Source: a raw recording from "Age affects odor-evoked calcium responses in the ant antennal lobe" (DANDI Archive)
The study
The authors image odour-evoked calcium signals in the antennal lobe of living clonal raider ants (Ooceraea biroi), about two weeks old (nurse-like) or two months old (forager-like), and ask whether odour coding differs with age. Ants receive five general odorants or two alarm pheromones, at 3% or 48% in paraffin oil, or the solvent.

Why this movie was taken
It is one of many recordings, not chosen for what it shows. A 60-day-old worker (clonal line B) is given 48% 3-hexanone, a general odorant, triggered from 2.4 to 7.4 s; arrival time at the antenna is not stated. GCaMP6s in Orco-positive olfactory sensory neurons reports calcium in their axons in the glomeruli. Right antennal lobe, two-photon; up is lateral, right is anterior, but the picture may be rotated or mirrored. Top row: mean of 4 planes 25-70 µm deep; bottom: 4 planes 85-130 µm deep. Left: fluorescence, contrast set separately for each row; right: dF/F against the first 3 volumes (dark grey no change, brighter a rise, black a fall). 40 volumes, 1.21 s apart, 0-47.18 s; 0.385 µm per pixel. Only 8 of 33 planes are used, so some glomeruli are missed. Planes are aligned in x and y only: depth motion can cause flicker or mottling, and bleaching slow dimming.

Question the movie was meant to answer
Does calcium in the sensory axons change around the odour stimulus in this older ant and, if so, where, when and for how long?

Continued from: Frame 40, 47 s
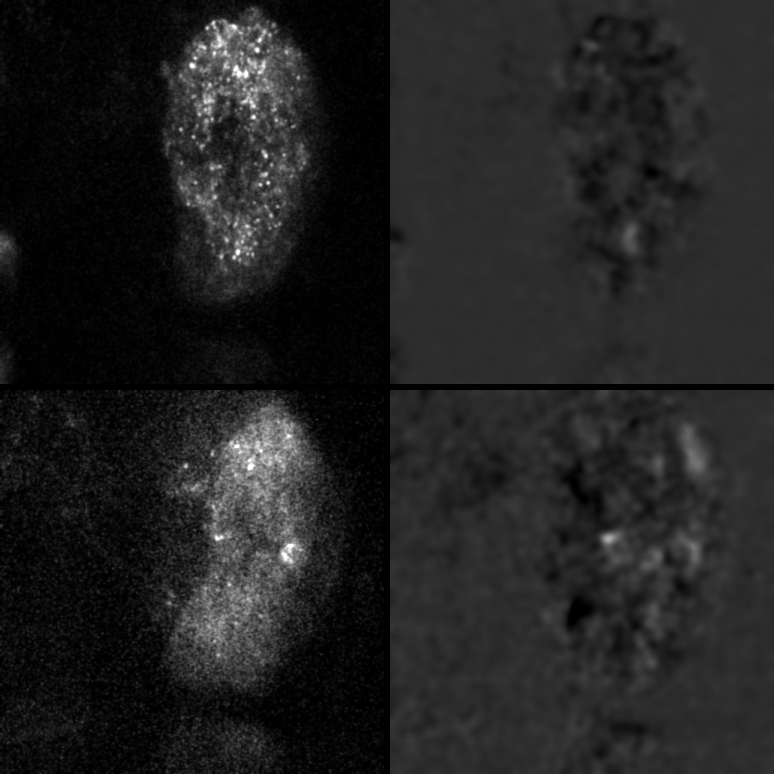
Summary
Olfactory sensory neurons carry odour information from the antenna to glomeruli in the antennal lobe, where calcium entering their terminals drives transmitter release. Here GCaMP6s reports that calcium in Orco-positive axons. Through the 0-2 s baseline the terminals showed no glomerulus-scale change. Calcium rose in a few deep sites from about 6 s, while 3-hexanone was being delivered. By 8 s a lateral-anterior patch, its neighbour and a medial patch had risen clearly, along with a rim around a bright compact cluster and a patch beside it. The lateral-anterior patch roughly doubled its signal, stayed high through 19 s, had lost about half its rise by 30 s and was still about 30% above rest at 47 s. The medial patch held a plateau from 10 to 15 s, had lost about half by 20 s and was near rest from 34-38 s. Most of the lobe showed no clear rise, as expected if few receptors bind this ketone strongly. Late central and posterior changes did not follow the odour and probably reflect tissue displacement.

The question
Largely answered for this ant and these planes. Calcium most likely rose around the stimulus at a few sites in the deep planes (85-130 µm). The rise was absent at 0-2 s, visible from 6 s, clear at 8 s, and outlasted the trigger. The medial site was raised for about 30 s; the lateral-anterior site was still raised at 47 s, about 40 s after the trigger. A second recording of this ant with the same odour shows the same main sites, whereas an alarm pheromone barely changes the lateral-anterior and medial ones, which argues against a generic puff or motion effect. In the shallow planes only a small lateral-tip spot (6-18 s) and a faint anterior margin (8-18 s) rose; tissue shifted then, so they are uncertain. Frames at 8, 19 and 31 s show the response best. Depth motion makes the late tail uncertain, and unsampled planes could hide other responses. Without solvent, odour specificity is not proven, and one ant cannot show an age effect.

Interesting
1. The medial terminals recovered well before the lateral-anterior ones, and did so again in the second recording. Neuron types may differ in firing duration or calcium clearance. Confidence is fairly high for different time courses, low for the cause. Repeated trials with antennal recordings and measured odour decay would separate these.

2. The compact cluster gained a rim that rose and decayed with the other sites. At 8-17 s its bright centre gained nearly as much fluorescence, so the hollow look is mostly a small rise on a bright core; later only the rim stayed raised. A rim recurs with the same odour, and an alarm pheromone lights up closely the same place as a filled patch, so a glomerulus there may respond to both. Confidence is moderate that calcium contributes, low for a true shell. Fast volumes with a calcium-independent marker and three-dimensional alignment would test it.

3. A faint body medial to the lobe brightened by about 20% at 8-12 s and was near rest by 19 s. It did so again with the same odour but hardly with the alarm pheromone. It might be other labelled neuropil, possibly of the opposite lobe, receiving odour input, or tissue moving into the planes. Confidence is moderate that it follows the odour, low for its identity. Imaging both lobes while stimulating one antenna, with solvent controls, would show whether it is odour-driven.

